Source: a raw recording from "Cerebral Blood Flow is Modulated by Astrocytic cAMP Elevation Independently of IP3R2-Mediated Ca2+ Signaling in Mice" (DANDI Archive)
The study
Astrocytes wrap the brain's blood vessels. The authors ask whether a rise in astrocyte cAMP changes vessel diameter, and whether this needs calcium release through the IP3 receptor type 2. bPAC, a bacterial enzyme that makes cAMP under blue light, was expressed in mouse cortical astrocytes by AAV.

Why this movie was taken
It is one of several two-channel recordings following cAMP and calcium in bPAC mice given blue light; it was not chosen for what it shows. Male C57BL/6j mouse, 11 weeks, somatosensory cortex, two-photon imaging. Both panels show the same field: left, Pink Flamindo (brighter when astrocyte cAMP rises); right, GCaMP (brighter when astrocyte calcium rises). Whether the mouse was awake is not stated for this file. The clock counts stored frames, one per 'second'; the true interval and scale are unknown. Both channels go dark at 39 to 41, probably detector shielding during the blue-light pulse, whose time is not stored. Frames 1-150 of 200 are shown, resized and smoothed, with fixed contrast for each panel; motion and bleaching are uncorrected. Flickering grain and fine ripples are detector noise.

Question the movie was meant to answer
Do astrocyte cAMP and calcium signals change after blue light in bPAC mice, and if so, when and where?

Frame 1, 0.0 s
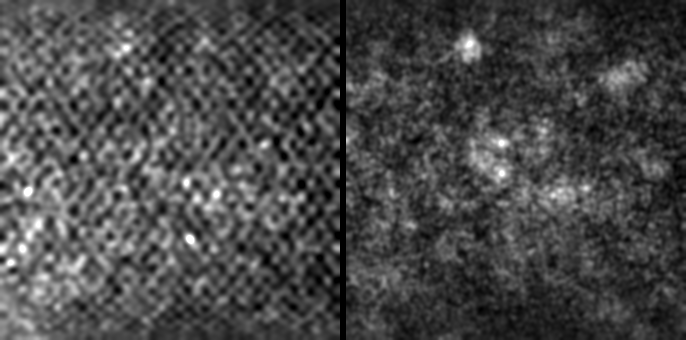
Protoplasmic astrocytes tile the somatosensory cortex, each extending fine, bushy processes through the neuropil and endfeet onto nearby vessels. Their cAMP normally reflects the balance between adenylyl cyclases, driven for example by noradrenaline acting on beta receptors, and phosphodiesterases. Their calcium rises largely through Gq-coupled receptors and IP3 receptor type 2 on the endoplasmic reticulum, with additional entry across the membrane in fine processes. Here bPAC lets blue light make cAMP directly, bypassing the receptors, so the experiment asks whether cAMP alone changes calcium as well.

Before the pulse, the astrocytes appear to be at baseline. GCaMP picks out a few compact bright patches, including a solitary one (the upper astrocyte; the field's orientation to the brain surface is unknown) and a central cluster with two bright spots, probably somata or thick proximal processes, over a dim mesh that is probably fine processes. One frame cannot separate active calcium from strong GCaMP expression. Pink Flamindo barely rises above detector noise, as expected if resting cAMP is low, though weak expression would look the same; the isolated bright specks in the close-up cannot be assigned to cells. No vessel or endfoot outline is clear.

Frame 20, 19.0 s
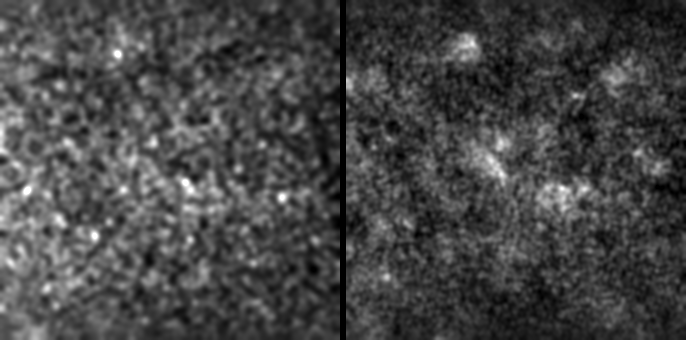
The astrocytes stay at rest: neither indicator shows a lasting change or a spreading event, which gives a steady baseline before the blue light. GCaMP stays concentrated in the same few patches, and the two spots of the central cluster flicker and blur into a streak without a clear rise and decay. Patches this constant fit cell bodies or thick processes with plenty of indicator at resting calcium better than a transient release from IP3 receptors, though small process events could be lost in the noise.

Pink Flamindo remains dim, but a weak patch recurs at the position of the upper GCaMP patch, so that astrocyte probably expresses both indicators (bleed-through is possible). Several of its specks also return at fixed places, so they are not all noise; they may be autofluorescent granules or aggregated indicator rather than local cAMP signals.

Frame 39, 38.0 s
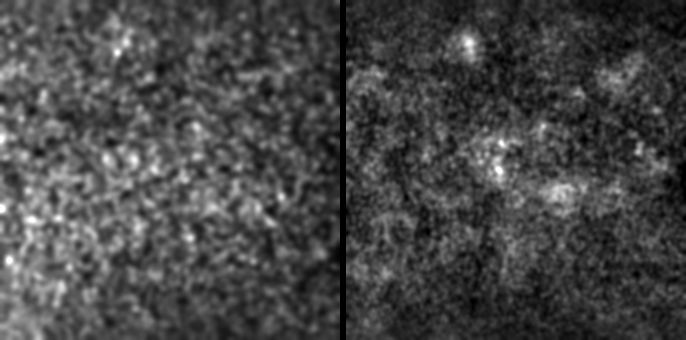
The astrocytes remain at baseline up to the last frame before the detectors go dark, with no sustained cAMP rise and no calcium wave. GCaMP stays in the same patches. The two spots of the central cluster trade brightness, but neither rises and decays and neighbouring processes do not follow. At 28 s its upper spot and the Pink Flamindo speck beside the upper astrocyte are both faint, but over this stretch each also dims without the other, so this looks like independent flicker of weak signals, not signalling or a clear shift of focus.

This quiet stretch matters because arousal can release noradrenaline and trigger widespread astrocyte calcium rises in other recordings of awake mice. None is visible here, so a later rise would not simply continue one already under way. The steady Pink Flamindo signal also gives no sign that the imaging laser, or bPAC's weak dark activity, is progressively building up cAMP, though a small increase or an already raised resting level could be missed in so dim a channel.

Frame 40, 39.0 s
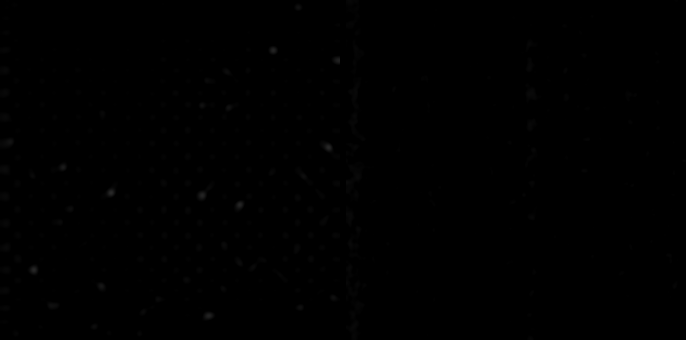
The astrocytes are probably receiving the blue light now, but neither their cAMP nor their calcium can be read. GCaMP and Pink Flamindo vanish together between one frame and the next, including the patches that had held steady since the start. Cells could not lose both signals so abruptly, so this fits shielded detectors, not a fall in either messenger. The residual specks and regular dot lattice are not cellular signals.

If the pulse falls in this gap, light absorbed by the flavin-binding domain of bPAC should switch on its cyclase, which makes cAMP from ATP throughout the bPAC-expressing astrocytes without needing a receptor. In other work, bPAC stays active for seconds to tens of seconds after the light ends, so cAMP could still be climbing when imaging resumes. The cAMP effectors PKA and Epac could then influence calcium. Any response that begins and ends within the gap would be missed.

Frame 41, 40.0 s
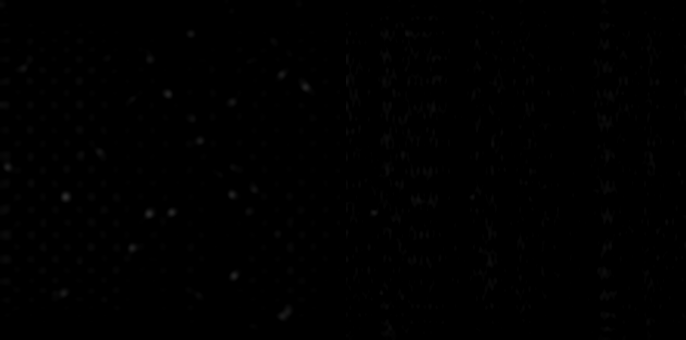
The astrocytes' cAMP and calcium remain unreadable, so this frame cannot show whether bPAC has begun to raise either messenger. No GCaMP patch has reappeared at the upper astrocyte or the central cluster, and Pink Flamindo shows no cell-shaped signal. The bright specks are almost all in new places from one frame to the next, as expected of random detector events and not of astrocyte processes or local cAMP signals. This sets them apart from the specks that returned at fixed places before the gap, which probably did come from the tissue.

If blue light is on now, bPAC is probably making cAMP in every lit astrocyte that expresses it, at a rate set by enzyme level and opposed by phosphodiesterases. The useful comparison will be the first readable frames against the steady baseline: a cAMP rise already present would point to synthesis during the gap, whereas a later climb would suggest slower accumulation or a slow indicator response.

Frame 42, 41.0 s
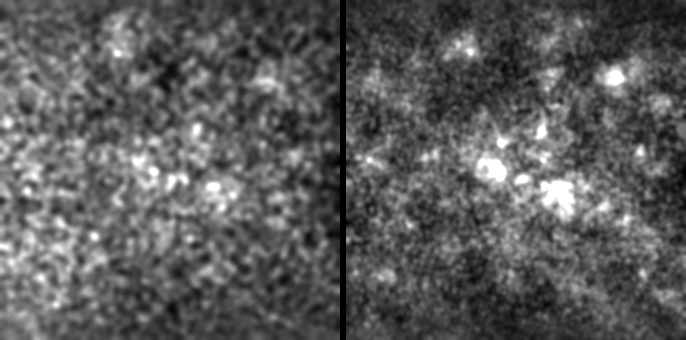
The astrocytes come out of the gap with both signals above baseline, which fits bPAC having made cAMP during the blue light and calcium having risen with it. Averaged over the field, GCaMP is about 58% above its resting level and Pink Flamindo about 17%. One cell near the central cluster shows a star-shaped soma with stubby processes, another a ring around a dim spot, possibly its nucleus, while the upper astrocyte has barely brightened. Separate cells and the mesh between them have also brightened, without a visible spreading front, as expected if each lit cell responds by itself.

Pink Flamindo peaks at several of the same cells, by about a fifth of the GCaMP rise. The fixed patches of the two channels had much the same ratio before the light, so bleed-through could supply most of this rise. Blue light might also photoactivate its mApple-type fluorophore, but in cultured cells without bPAC it changed Pink Flamindo little (PMC5544736). The cells keep their places and the fixed specks stay visible, so refocusing is unlikely to be the main cause.

Because both signals are already high, the order is hidden. PKA can strengthen release through IP3 receptor type 2 (PMC5471599), one possible link. Noradrenaline from a startle is another, since it raises astrocyte calcium with no detectable cAMP change (PMC6981284).

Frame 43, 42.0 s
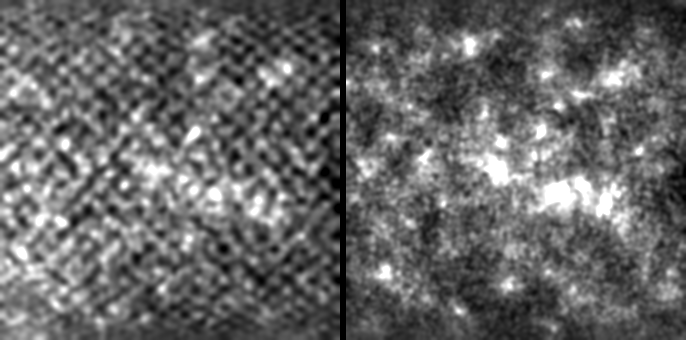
The astrocytes' calcium is still climbing, so release and entry continue to outpace clearance after the gap. GCaMP over the field goes from about 58% to 94% above rest, and Pink Flamindo from about 17% to 25%. The growth is uneven: the upper astrocyte, almost unchanged a frame ago, now brightens clearly; the soma or thick process beside the star-shaped cell nearly triples its rise, so the two form a nearly continuous band; and outlying cells join in. The later cells could have less bPAC or slower calcium build-up, or could be recruited by neighbours through gap junctions; two frames cannot establish spread.

Pink Flamindo gains a patch in the same band, again in the proportion that bleed-through could produce, and shows no clear rise in the upper astrocyte. Its field average does climb, but that need not be cAMP.

The ring fills in and one compact outlying soma becomes elongated. The other cells keep their places and the fixed Pink Flamindo specks remain, so calcium rising in processes explains this at least as well as a focal shift. The ring's dim centre is therefore weaker evidence for a nucleus.

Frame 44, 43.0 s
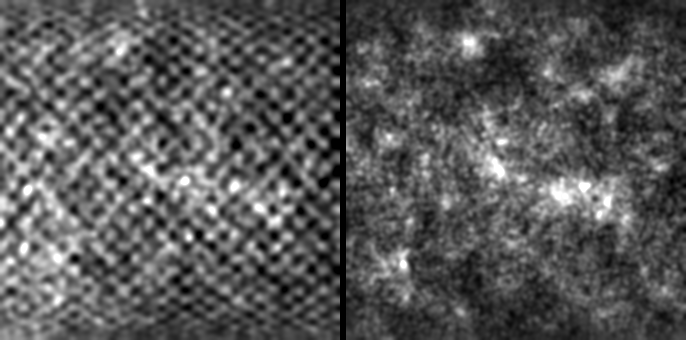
The astrocytes' calcium signal is now falling, and Pink Flamindo falls less: GCaMP keeps about half of its peak rise over the field and Pink Flamindo about 60%. GCaMP dims in the star-shaped cell, its neighbours and the mesh between them, and the bright band breaks into separate spots. Calcium is probably being pumped back into the endoplasmic reticulum and out of the cells faster than it is released; cAMP could outlast it, though one step cannot show that.

The dimming is uneven. The upper astrocyte stays bright, and the outlying astrocyte on the opposite side of the cluster is still gaining as the others fade, now showing a bright soma with branching processes. Its bright part sits a little away from where it was a frame ago, but the other cells keep their places, so a later response entering another part of that cell is more likely than tissue movement. A weak Pink Flamindo rise accompanies it, as cAMP or bleed-through would. Pink Flamindo still marks the central cell.

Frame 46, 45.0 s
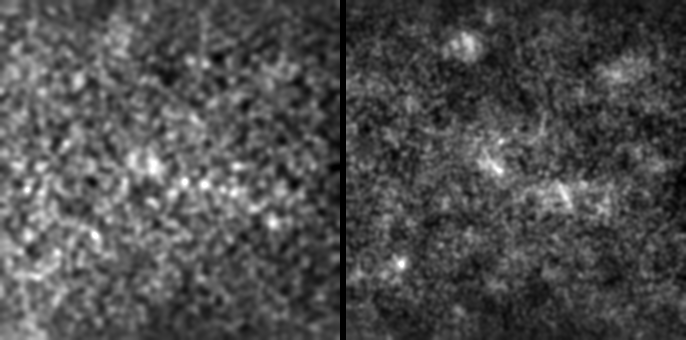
The astrocytes' calcium signal keeps falling while Pink Flamindo stays raised, so calcium may be recovering before cAMP does. By 45 s GCaMP over the field has lost about nine tenths of its peak rise, whereas Pink Flamindo still holds about a third of its smaller one, so bleed-through alone no longer accounts for it. The upper astrocyte, spared at first, now dims and broadens too. A fall shared by cells that keep their places fits real clearance better than a focal shift. SERCA and plasma-membrane pumps are probably outpacing release, perhaps because high calcium inactivates IP3 receptors or stores run down.

The outlying soma opposite the upper astrocyte shrinks to a compact spot but keeps most of its rise, so it responded later and recovers later than its neighbours.

Pink Flamindo shows a two-lobed patch on the central astrocyte, over a diffuse glow still slightly above baseline. Lingering bPAC activity and slow phosphodiesterase breakdown could sustain cAMP there. Photoactivation is a weaker explanation if the frames are near a second apart: in the related indicator R-GECO1 it decays with a half-life under a second (PMC3586699).

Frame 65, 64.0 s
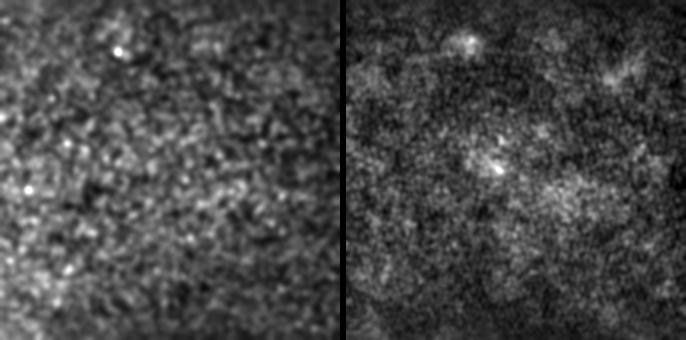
The astrocytes return to rest: calcium reaches its pre-light level by about 46 to 47 s, and Pink Flamindo settles to its own by about 49 s. The central cluster shows its two spots again, the outlying soma opposite the upper astrocyte fades to almost nothing by 48 s, and the bright streak in the neighbouring cell gives way to a dim, broad patch. The upper astrocyte persists. No second calcium rise or wave appears. A cell back at its earlier brightness in its earlier place fits clearance by pumps, with stores presumably refilling.

The two-lobed Pink Flamindo patch on the central astrocyte is gone by 47 to 48 s, so any cAMP there outlasted calcium by only a few frames. A glow remains visible, but it is no brighter than the one present before the light, apart from small excursions such as one at 61 s that form no cell shape. It therefore gives no evidence of lasting cAMP: phosphodiesterases have probably removed most of what bPAC made, if this indicator could see it, while cAMP changes too small for so dim a channel could persist.

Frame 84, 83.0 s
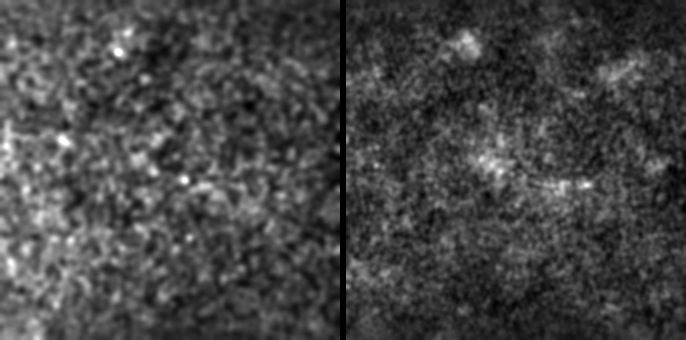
The astrocytes stay at rest after their brief response: GCaMP shows no second sustained calcium rise or wave, and Pink Flamindo stays at its pre-light level with no further climb. The upper astrocyte is steady. The two spots of the central cluster still trade brightness, much as they did before the light.

In the neighbouring astrocyte, the broad patch sharpens at 70 s, softens, then resolves at 83 s into a thin arc ending in a bright spot. This could be local calcium in a process, but flicker of a dim structure or a small focal shift fits as well.

Pink Flamindo's glow is strongest away from the brightest GCaMP patches, but it has the same distribution as before the light, so it reflects resting indicator, tissue background or uneven detection and not a surviving response. If bPAC's cyclase has shut off and phosphodiesterases have caught up, this is what the channel should show; a small remaining cAMP rise could still be hidden.

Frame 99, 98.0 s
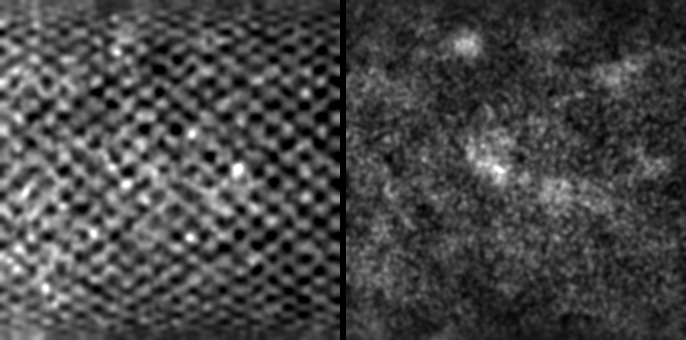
The astrocytes remain at rest, with no new calcium wave and no cAMP rise. GCaMP holds in the upper astrocyte, and the central cluster only shifts between paired spots and a streak, as it did before the light. The thin arc in the neighbouring astrocyte has gone by 86 s, leaving a broad patch with an occasional bright spot, so nothing shows a sustained calcium response in that process. Resting release, reuptake and pumping are probably near balance.

Pink Flamindo averages its pre-light level throughout, including the frames crossed by detector lattice. Several specks repeatedly dim and return at the same places, as they have since the start, which fits granules or aggregated indicator seen in noise better than local cAMP pulses. No cAMP left over from bPAC is detectable; a small amount confined to a few processes could be missed.

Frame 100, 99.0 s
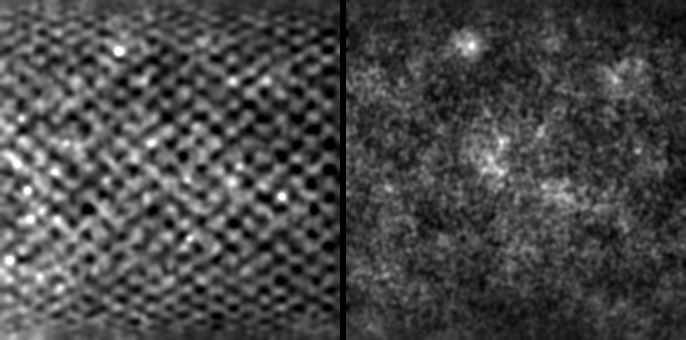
The astrocytes do not visibly change state: neither calcium nor cAMP moves by more than its usual flicker. GCaMP holds in the upper astrocyte, while the central cluster's bright lower spot dims as its upper spot returns, the same exchange seen before the blue light. The neighbouring astrocyte's patch fades slightly, with no rise passing between cells, so calcium release and clearance are probably still near balance.

The Pink Flamindo speck at the upper astrocyte brightens while that cell's GCaMP stays nearly level. One frame of brightening in a speck that has flickered since before the light fits noise or a small focal change better than a local cAMP pulse. Elsewhere the lattice rearranges without forming any cell shape, and the field as a whole is at its pre-light brightness, so no cAMP left by bPAC is detectable.

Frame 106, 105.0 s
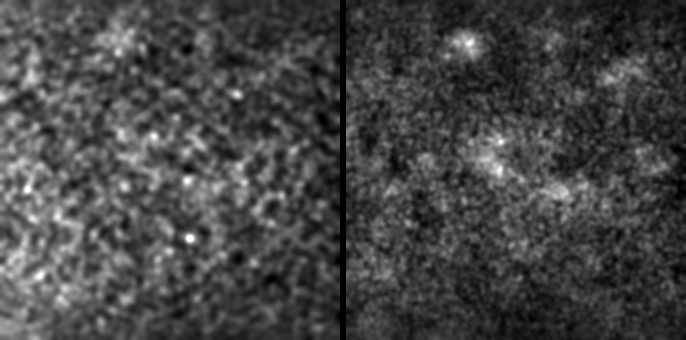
The astrocytes stay at rest, with no new calcium rise and no clear change in cAMP. GCaMP holds in the upper astrocyte, the central cluster keeps exchanging brightness between its two spots, and the neighbouring astrocyte's patch gains a bright spot at 102 s, loses it, and partly regains it by 105 s. None of these changes passes to another cell, so they fit resting flicker or small focal shifts better than renewed release from IP3 receptors.

As the detector lattice clears, Pink Flamindo's diffuse glow is again visible at about its pre-light level, so it marks resting indicator and background and not surviving cAMP. At 105 s a weak, broad Pink Flamindo patch lies over the upper astrocyte, whose GCaMP barely changes. A similar haze came and went at 101 s, and a patch recurred there before the light, so this probably shows indicator in that cell or bleed-through, not a new cAMP rise.

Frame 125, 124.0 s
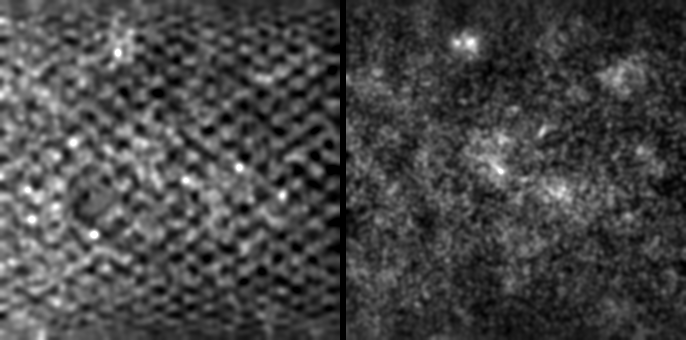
The astrocytes stay at rest, with no new calcium wave and no cAMP rise. GCaMP holds in the upper astrocyte and the neighbouring patch, while the central cluster goes from paired spots to a broad or streaked shape and back. A small bright spot between the cluster and the neighbour shows at 108, 114 and 124 s. It lies on a fixed structure that has flickered at this place since before the light, so it is probably a thick process or other small labelled part at resting calcium; a brief local rise there cannot be excluded. Calcium release and clearance are probably still near balance.

Pink Flamindo stays at or slightly below its pre-light level, which gives no sign of cAMP outlasting the light. The weak patch over the upper astrocyte comes and goes without a matching GCaMP change, again arguing against a new response there. A round dim area within the detector lattice at 124 s is no darker than the same place in other frames and identifies neither a neuronal soma nor a vessel.

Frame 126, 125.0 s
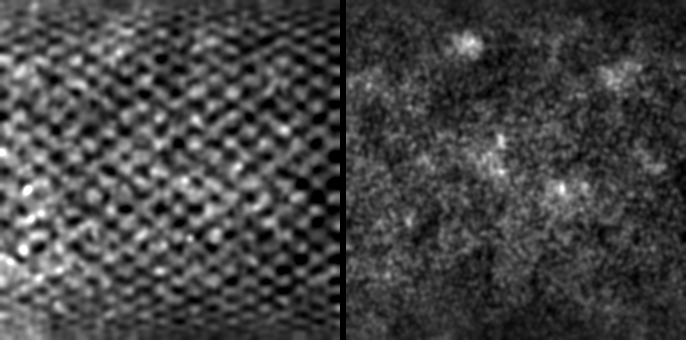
The astrocytes show no new calcium or cAMP response in this step. GCaMP in the central cluster shifts between its usual shapes, and the neighbouring astrocyte's patch regains a bright spot at a place where one has come and gone before. The upper astrocyte softens slightly but persists. The small spot seen near the cluster at 124 s is very faint now; it has dimmed and returned in this way since before the light, so its loss is flicker of a fixed structure and not the end of a calcium event. Nothing passes from cell to cell, so release and pumping probably remain near balance.

Pink Flamindo shows no cell shape within the rearranged detector lattice, and averaged over the field it remains within a little of its pre-light level. Any cAMP still being cleared by phosphodiesterases is therefore too little for this channel to show.

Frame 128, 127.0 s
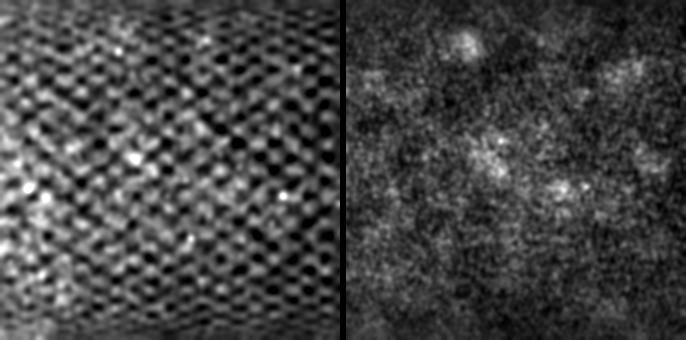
The astrocytes show no new calcium or cAMP response, and their calcium release and clearance probably remain near balance. GCaMP holds in the upper astrocyte. The central cluster loses its upper spot at 126 s and partly regains it at 127 s beside a broader streak, while the neighbouring astrocyte's bright spot softens and a small point next to it sharpens. A fainter patch beyond that neighbour dims and returns over the same frames. Such brief, reversible changes in several cells fit small focal shifts or noise better than a shared calcium event, and nothing spreads between cells.

One Pink Flamindo speck stays in nearly the same place through all three frames while most others change, so it probably belongs to the tissue, perhaps a granule or aggregated indicator, and its steadiness gives no sign of a local cAMP pulse. Averaged across the lattice, Pink Flamindo is slightly below its pre-light level, so no cAMP from bPAC is detectable.

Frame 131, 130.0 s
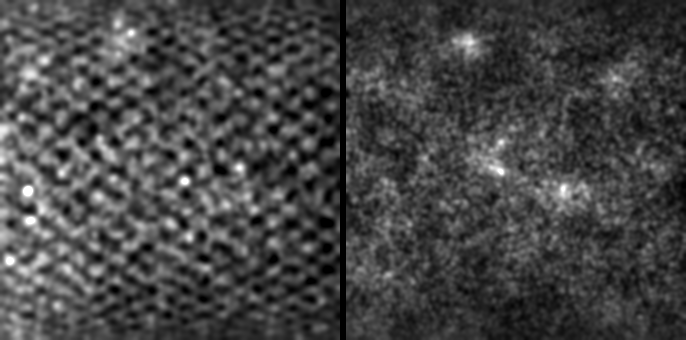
The astrocytes show no new calcium or cAMP response, so calcium release and clearance are probably still near balance well after the light. GCaMP holds in the upper astrocyte. The central cluster blurs into a broad patch, then returns to paired spots at 130 s. The small point beside the neighbouring astrocyte broadens at 128 s, fades at 129 s and is gone at 130 s, when the cell's own bright spot sharpens. A local calcium event in a process could look like this, but the central cluster softens and sharpens over the same frames, so a small focal shift is at least as likely.

Pink Flamindo's weak patch over the upper astrocyte becomes clearer by 130 s without a GCaMP rise. It has come and gone there since before the light, so it marks indicator or bleed-through better than new cAMP. The steady speck persists, supporting a tissue granule or aggregate. The field as a whole is not above its pre-light Pink Flamindo level, so slow cAMP breakdown, if it continues, leaves no visible excess.

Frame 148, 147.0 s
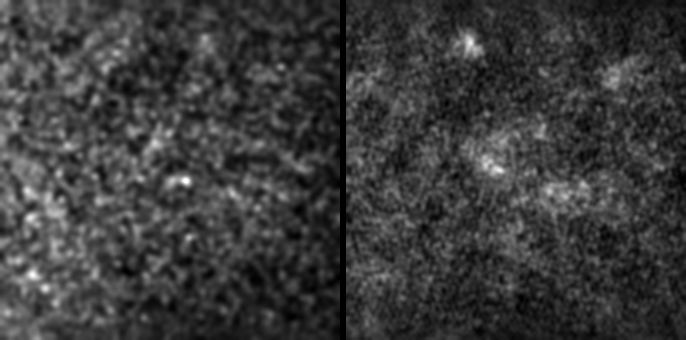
The astrocytes still show no new calcium or cAMP response; what this interval adds is that both indicators become dimmer together. Pink Flamindo drops step by step and by 147 s is about a fifth below its pre-light level, and GCaMP over the field also falls, by about a tenth. A loss shared by both messengers, across most cells and the speck that had been steady, fits a focus or optical change, tissue movement in depth or bleaching better than a true fall in cAMP and calcium. Cyclase activity left over from a brief pulse should have decayed by now, going by bPAC's lifetime in other work, and there is no Pink Flamindo excess to suggest lasting cAMP.

GCaMP holds in the upper astrocyte, slightly dimmer. The central cluster shows paired spots at 136 s, dims at 144 s and regains its lower spot by 147 s, while its neighbour loses its bright spot and becomes a broad patch. A weak patch beyond the neighbour appears from 133 s and fades by 147 s, without spread, so focal drift fits as well as local calcium.

The fixed Pink Flamindo speck stays steady to about 144 s and then dims with the rest of the field.

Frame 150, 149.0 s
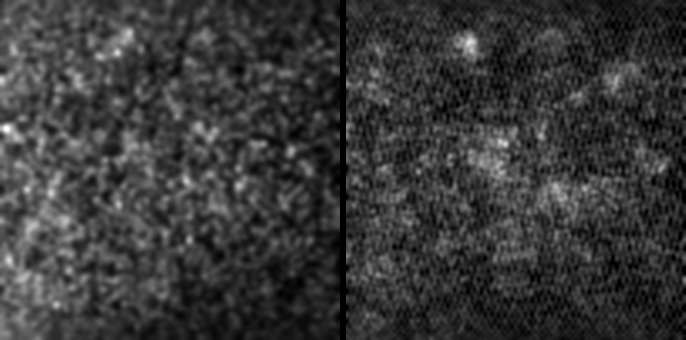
The astrocytes end the shown stretch with no new calcium wave or cAMP rise, and with both indicators still slipping below their pre-light brightness. GCaMP holds in the upper astrocyte, and the central cluster regains its upper spot at 148 s. A short line beside the cluster at 148 s crosses the small structure that has flickered there throughout and is much fainter a frame later, so it could be brief calcium in a fine process, or focus or noise. A faint round patch beside the upper astrocyte is visible too; it lies where a dim patch was already present before the light, as expected of a cell at resting calcium.

Pink Flamindo's glow is now about a quarter below its pre-light level, and its bright central speck at 147 s, at another fixed place, vanishes within a frame and marks no cAMP pulse.

Overall, both signals rose across the blue-light gap and peaked together at 42 s. Calcium was back at rest by about 47 s and Pink Flamindo by about 49 s. That small lag fits bPAC's cAMP briefly outlasting calcium, but most of the Pink Flamindo rise follows GCaMP closely enough to be bleed-through, and no lasting cAMP rise is shown. Without a bPAC-free control, the light itself or arousal could also have raised calcium.

